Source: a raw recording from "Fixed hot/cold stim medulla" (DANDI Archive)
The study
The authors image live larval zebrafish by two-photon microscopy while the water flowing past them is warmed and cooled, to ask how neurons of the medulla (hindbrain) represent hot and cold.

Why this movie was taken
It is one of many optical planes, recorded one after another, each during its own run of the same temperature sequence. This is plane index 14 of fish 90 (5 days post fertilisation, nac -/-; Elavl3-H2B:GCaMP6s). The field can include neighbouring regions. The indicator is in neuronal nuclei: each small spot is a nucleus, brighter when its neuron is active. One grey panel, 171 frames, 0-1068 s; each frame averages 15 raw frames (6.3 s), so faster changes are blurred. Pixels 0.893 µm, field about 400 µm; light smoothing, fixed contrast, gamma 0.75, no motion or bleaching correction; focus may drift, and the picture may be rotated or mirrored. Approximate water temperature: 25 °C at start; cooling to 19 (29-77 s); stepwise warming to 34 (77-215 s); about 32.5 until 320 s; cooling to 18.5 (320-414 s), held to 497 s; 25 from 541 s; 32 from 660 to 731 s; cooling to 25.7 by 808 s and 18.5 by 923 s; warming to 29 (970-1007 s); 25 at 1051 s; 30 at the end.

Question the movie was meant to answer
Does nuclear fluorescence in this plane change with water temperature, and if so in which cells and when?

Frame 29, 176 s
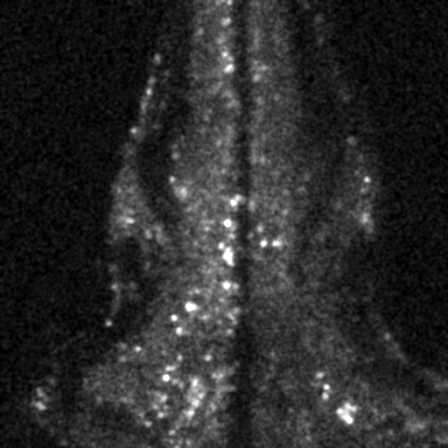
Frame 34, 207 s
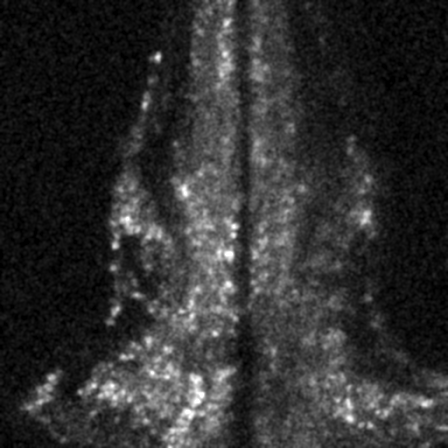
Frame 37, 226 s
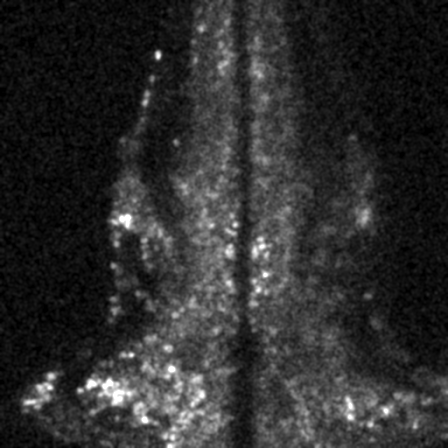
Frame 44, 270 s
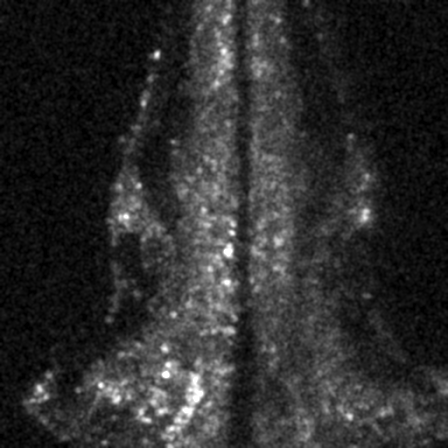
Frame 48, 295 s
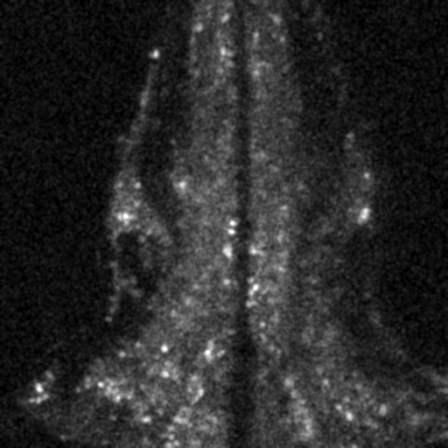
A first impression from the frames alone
Heat response comes in two stages, and the switch between them is abrupt both times. Shown: in both heat periods a sparse state comes first, with the diagonal scatter, the midline row and a few broad-region nuclei lit (163-188 s and 635-666 s). It is then replaced within one or two frames by a second state (207-226 s and 672-697 s). In that state the lateral broad-region cluster, the strip, the cells around the lateral gap and the outer cell group are bright and the diagonal cells are lost. The second switch comes after the water has already reached about 32 C and coincides with blurring. The second state then fades over tens of seconds. Inference: neurons may switch between two network states, perhaps pre-swim and post-swim, rather than follow temperature smoothly. A repeatable jump in tissue depth at each movement is the main rival.

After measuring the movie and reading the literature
Abrupt heat "switch" is probably a focus jump
In a warmed fish larva, one set of bright hindbrain cells is replaced by another within seconds in both heat periods, but landmark cells suggest that the tissue shifts in depth at those moments, so most of the switch is probably a different slice coming into focus, on top of a real response to heat.

When the water around this larva is warmed, a sparse set of hindbrain nuclei brightens first: a diagonal scatter, a midline row and a few caudal cells. In 2 of 2 heat periods a second, lateral and caudal set then takes over within one to three 6 s frames: at 201-213 s the first set drops from 0.55 to 0.17 and the second rises from 0.11 to 0.91; at 666-684 s the figures are 0.65 to 0.06 and 0.15 to 0.92. With cells picked on half of the frames, 30-40% of 60 nuclei are lost against 2-10% in quiet intervals, so the replacement is partial.

Depth and movement could not be measured directly: there is no reference stack, inert marker or tail record. Indirect tests favour a depth jump over a switch of network state. Two landmarks in the lateral strip step at the events: the lower pair changes more than almost anywhere else in the recording at 3 of 3 events in neighbouring plane 15 and 2 of 3 in the main plane; the first main switch is unexceptional (88-89th percentile). In plane 15 the landmark balance follows the second set in hot water (rank correlation 0.93), and in cool water 55 of 64 second-set nuclei are still brighter when the landmarks look that way. At 314 s, 11 of 34 steady nuclei vanish for one frame and return, the highest of 169 frames.

Several measurements do not help. The landmark ratio fails in the main plane (0.06). Steady nuclei dim at the switches (4/38, 10/38, 3/32 and 17/32 below 0.4) but also at other times. Whole-image matching between planes is ambiguous, and plane 15's first frames do not match the second state especially.

Plane 15 repeats the switch; plane 8 of the same fish does not, keeping 0.96-0.98 of its earlier contrast while other nuclei join. Two other fish give partial, inconclusive changes; plane 1 is unusable. The claim is therefore about two neighbouring planes of one fish.

Heat activity is present as well: plane 8 gains nuclei, and the main field brightens 1.36-fold for one frame at 678 s on both sides, perhaps a struggle, which is inference. Frame averaging could hide a movement but would not make two lasting cell sets.

The record says nothing on this. Axial motion posing as activity is known (PMC7318612), as are heat and heat-by-swim neurons in this preparation (PMC10310322). What remains is a warning for analyses of these planes, so interest is low.

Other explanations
1. Network switch between two activity states (first reader), about 12%. For: abrupt, repeated, in hot water, whole-field brightening at 678 s, and a weak landmark step at the first main switch. Against: landmark steps at 5 of 6 events across two planes, including one on cooling; 11 of 34 steady nuclei dropping out for one frame at 314 s; plane 8 of the same fish keeps 0.96 and 0.98 of its pre-switch contrast while new nuclei join.
2. Smooth temperature coding with no depth change, under 5%: A falls and B rises in 1-3 frames, the second time at flat 32.3 °C.
3. A contrast lost only because surroundings brighten: small part. Raw A centres fall too (0.51 to 0.35; 0.56 to 0.28), though at frame 109 the centre is 0.47 with the annulus raised to 0.38.
4. Lateral motion, bleaching, saturation, splicing: not the main cause.
5. Real heat recruitment within B: likely true as an added component. In plane 15 B nuclei are visible but weak in cool frames even at B-like gauge (mean contrast 0.046), and plane 8 gains nuclei in heat.

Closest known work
Nearest, PMC7318612 (opened), Ryan and colleagues 2020: axial shifts of several microns in behaving mice cause false intensity changes and alter apparent correlation with running. Same: depth change mimicking activity. Different: mouse cortex synapses, inert vessel marker. Left as new: only that these particular planes appear to suffer from it, a data-quality note.
PMC10310322 (opened), MINE 2023: two-photon H2B:GCaMP6s in larval zebrafish under laser heating at 22-30 °C, planes 5 µm apart; temperature-rate and heat-by-swim neurons. Same: preparation. Different: the passages read describe no two-stage switch.
PMC12889612 (not opened; abstract): internal state transitions in larval zebrafish; not a heat experiment.

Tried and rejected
Similarity to low-activity main-plane templates: changed at the switches but mixed activity with depth. Midline position and trunk width: too noisy in the main plane, and width depends on brightness. Median of steady nuclei: falls at the switches but also at other times, so not specific. Pair/tip ratio in the main plane: not valid; tip and pair singly follow B there (0.84, 0.77 over hot frames). Cross-plane image matching at the two main switches: ambiguous. Plane 1: lost.
Raw-data handling: each frame averages 15 raw frames (6.3 s) and no motion correction was applied. Averaging can hide a fast movement and blend two depths in one frame, and absence of correction leaves drift in, but neither would create two cell sets lasting many frames. The whole recording was used, so excerpting is not a cause.

